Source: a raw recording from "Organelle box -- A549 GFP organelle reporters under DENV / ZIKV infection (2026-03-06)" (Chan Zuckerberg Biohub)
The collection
Live A549 human lung adenocarcinoma cells, each well carrying one GFP-tagged organelle marker (MAP4, TOMM70, VPS35, ATG101, ATP1B3 or PEX3), were imaged in 3D every 6 h on a spinning-disk confocal in two uninfected wells, one Dengue-infected and one Zika-infected. For this marker there are 17 uninfected fields, 9 Dengue and 9 Zika.

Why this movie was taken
It is one uninfected control field, from well A3, not chosen for what it shows. Left: GFP-tagged VPS35, a marker for retromer/endosomes, as a maximum projection that may not span the whole cell depth, reduced in size, gamma 0.7; the brightest parts can saturate. Right: label-free phase, one plane, reconstructed from brightfield. Scale 0.353 µm per pixel. There are only 4 frames, at 0, 6, 12 and 18 h after the first; filming began a few hours after virus was added to the infected wells. Cells can move, divide or detach unseen between frames. No channel reports infection, and the machine-predicted nucleus and membrane channels are not shown. Bleaching, drift and focus are uncorrected. Fields of one well may overlap and are not independent replicates.

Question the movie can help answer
Without virus, what do the VPS35 signal and the cells look like over 18 h, as a baseline for the infected wells?

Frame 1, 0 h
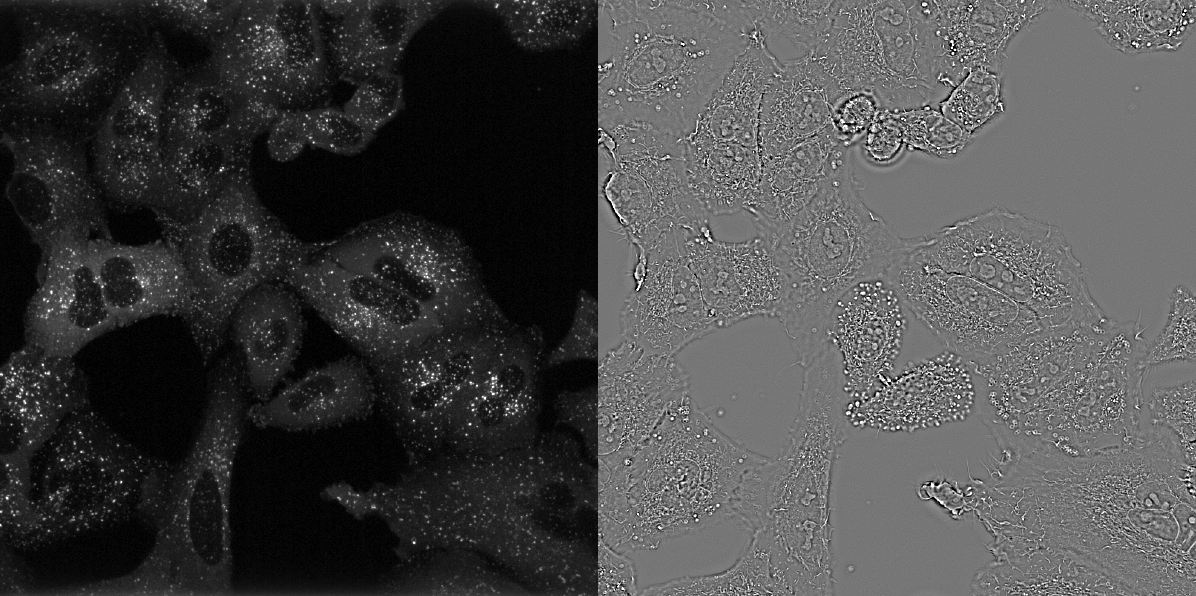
These A549 lung epithelial cells carry GFP on VPS35, the core subunit of retromer. From other work, retromer cycles between cytosol and endosome membranes, where Rab7 and sorting nexins recruit it. There it rescues receptors and transporters from lysosomal breakdown, sending them to the Golgi or back to the cell surface. Flaviviruses enter through endosomes, so this virus-free well shows how much endosome number, position and brightness vary on their own over 18 h.

Both retromer pools are visible now: a diffuse haze fills the cytoplasm and is weak in the nuclei, while bright puncta mark retromer concentrated on endosomes. Many cells gather puncta beside the nucleus, probably because dynein draws endosomes toward the microtubule-organizing centre; others, such as the elongated cell, spread them more widely. Dots over nuclei are probably endosomes above or below them, flattened by the projection. Haze and puncta brightness already differ between neighbours, so cell-to-cell variation exists without virus.

Most cells are flat and spread in an incomplete sheet with open space to migrate or divide into. Two central cells are compact and studded with beads in phase, with a dim haze and fewer puncta; they may be stressed, blebbing or incompletely spread. A few cells near the upper gap are rounded, from division, poor attachment or early death; one frame cannot say which.

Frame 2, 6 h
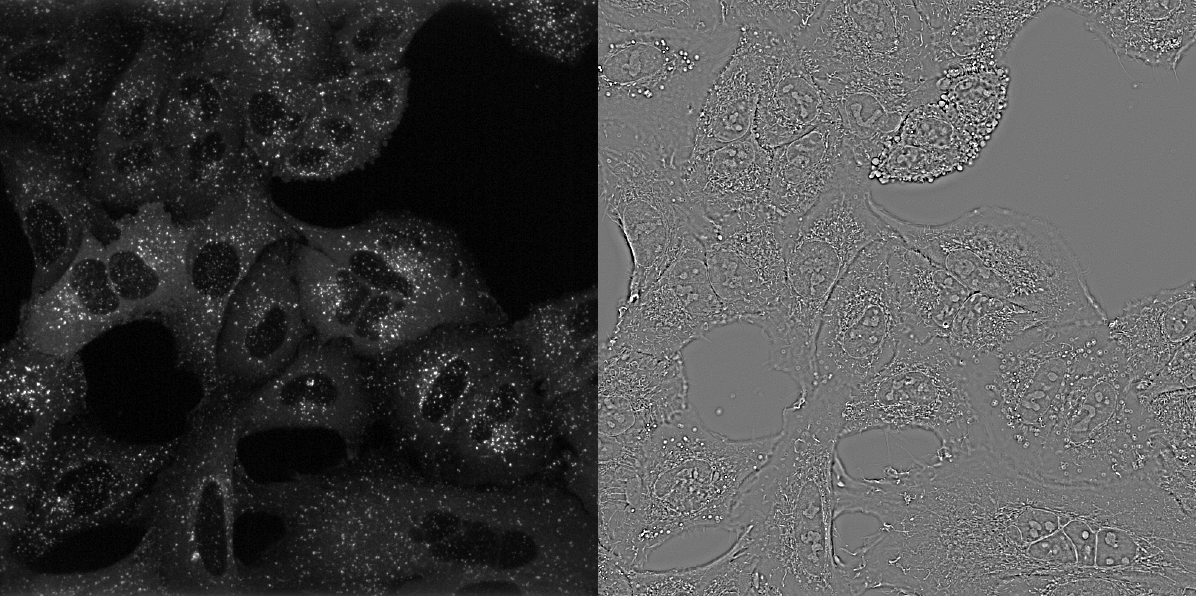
Over six hours the cells closed much of the open space by spreading. The two compact, beaded cells have flattened into smooth, broad cells touching their neighbours, so impending death is unlikely; they were probably incompletely spread, perhaps daughters of a recent division. The cluster by the upper gap, rounded earlier, is now a broader but still beaded group, so it may be passing through the same state. The large lower cell has pushed its edge toward the elongated cell, leaving smooth-edged holes in the sheet.

In the bright central pair, two nuclei have become three. The lower cell probably divided unseen, since two smaller nuclei now lie where one was, each with its own VPS35 cluster. That would mean both daughters inherited endosomes and regathered them beside the nucleus.

Elsewhere retromer keeps its mix of cytosolic haze and puncta: clusters shift around nuclei, while the large lower cell keeps its endosomes scattered. Spreading, probable division and rearranged clusters therefore all occur without virus.

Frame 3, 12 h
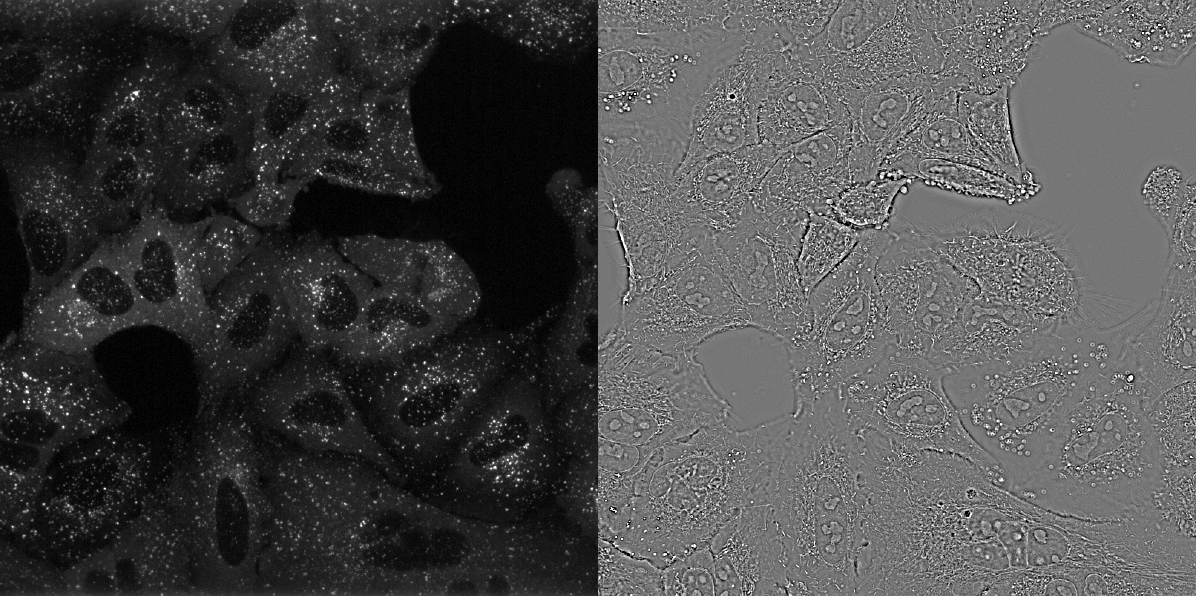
Division now drives much of the remodelling. The outer cell of the central trio has withdrawn the broad sheet that reached its right-hand neighbour, leaving hair-like retraction fibres, membrane tethers still stuck to the substrate. Its nuclear outline is gone in phase, and a dark bar about 13 µm long and 4–5 µm wide crosses its VPS35 haze, so it is probably in metaphase, with aligned chromosomes excluding the protein. A rounded cell elsewhere in this dataset shows the same bar and fibres. Simple retraction would not explain the bar.

The single flat cell left of the trio, with one round nucleus at 6 h, is no longer there. Two small compact cells carrying puncta lie in its place, so it probably divided unseen. The earlier probable daughters have moved their nuclei from roughly 11 to 21 µm apart, each with its own retromer cluster.

Most of the beaded cluster has flattened, supporting a reversible state, and cells have filled the smaller lower holes. The upper gap's inward arm, present from the start, has not deepened; it has widened along the trio where that cell drew in.

Retromer stays punctate with cytosolic haze, and no well-wide shift appears. Retraction and compaction alone therefore cannot be read as viral damage.

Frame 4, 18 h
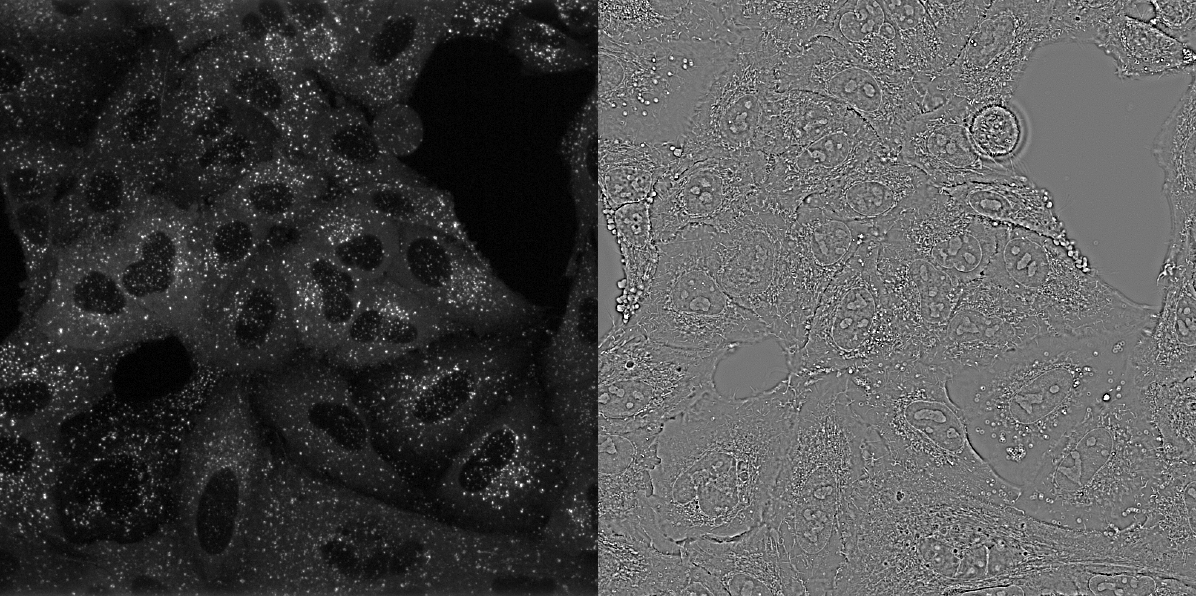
Several divisions have now finished and the daughters are filling the sheet. Two nuclei lie where the trio's outer cell was, each in a flat cell with its own retromer cluster, and the outer daughter has spread a broad sheet toward its right-hand neighbour. In other epithelial cells daughters respread along retraction fibres (PMC7614879); the fibres left here at 12 h could have guided this.

The two small compact cells beside the trio have also flattened, each with a clear nucleus and nearby puncta, as expected of daughters. At the left edge, two small beaded cells with dim haze lie where one large cell was, so it probably divided unseen too. A top-edge cell may have done the same: two nuclei, a small extra nuclear fragment and two retromer clusters replace one large nucleus, although cells can enter from outside the field there.

Together the spreading cells closed the gap's inward arm, and the lower hole shrank from about 640 to 230 µm². A newly round cell at the gap's edge, about 18 µm across, has dim haze and few bright puncta; it may be entering mitosis or detaching.

Elsewhere retromer keeps its cytosolic haze and scattered or perinuclear endosomes. Over 18 h this virus-free field shows repeated rearrangement without lasting endosome loss, clumping or swelling, so infected wells must exceed this cell-to-cell and division-linked variation.

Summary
Retromer moves between the cytosol and endosome membranes, where it rescues receptors and transporters from lysosomal breakdown. VPS35 shows both pools throughout, as cytosolic haze and as endosomal puncta, scattered in some cells and gathered beside the nucleus in others.

At 0 h the A549 cells form an incomplete sheet with several compact, beaded cells. By 6 h the two central beaded cells have flattened, and the bright central pair shows three nuclei, probably after a division. By 12 h the trio's outer cell has drawn in with retraction fibres and a dark chromosome-like bar, so it is probably in metaphase, and two compact cells replace the flat cell beside the trio. By 18 h both sets of probable daughters have spread with endosome clusters, a left-edge cell and perhaps a top-edge cell have also become two, the gap's inward arm has closed, and one newly round cell sits at the edge. Open substrate falls from about 25% to 8% of the field. All completed divisions are inferred across six-hour gaps.

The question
The movie answers partly. Without virus, VPS35 keeps its haze and puncta in all four frames, with no field-wide loss, clumping or swelling of endosomes; detectable puncta stay at about 45–52 per 1000 µm² of cell area. Two other uninfected fields, one from each well, give 44–51 and one Dengue-well and one Zika-well field give 47–54, so this crude count does not separate them. Individual cells vary widely: some hold dense perinuclear clusters and others scattered dots (0 and 18 h), while compact or rounded cells can show dim haze and few puncta (0 and 18 h). Cells also spread (0 to 6 h), retract for probable mitosis (12 h) and probably divide (by 6, 12 and 18 h), so these changes alone do not indicate infection. Few fields, six-hour gaps, saturation and uncorrected bleaching or focus prevent a firm quantitative baseline; that needs all the uninfected fields and matched infected fields.

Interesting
1. The large lower cell contains several nuclei or deep nuclear lobes, already partly in view at 0 h and clear from 6 h, while its endosomes stay scattered. Failed cytokinesis, fusion or a lobed nucleus could explain this; extra centrosomes might disperse endosomes. I am fairly sure of the nuclei, because phase shows sharp borders between them, but unsure of the cause. DNA, membrane and centrosome labels would test it.

2. The trio's outer cell probably reaches metaphase at 12 h without a fully round, haloed outline. Its puncta stay about as numerous as at 6 h, but the brightest stand out roughly a third less. A metaphase cell elsewhere in the dataset also keeps bright puncta, so wholesale retromer release in mitosis is unlikely; endosomes moving out of focus or a brighter haze in a thicker cell could explain the dimming. Minute-scale 3D imaging with DNA and endosome labels would separate these.

3. Phase-visible beads mark compact cells at 0 and 6 h and the probable new daughters at the left edge at 18 h, and the earlier ones mostly disappear during spreading. Some edge beads carry faint VPS35 haze but no bright puncta, which suggests cytosol-filled blebs, known in other cells during cytokinesis and spreading (PMC6391022). The beads may therefore often mark recently divided cells. Folded membrane or lipid droplets could contribute; membrane and neutral-lipid dyes would test it.

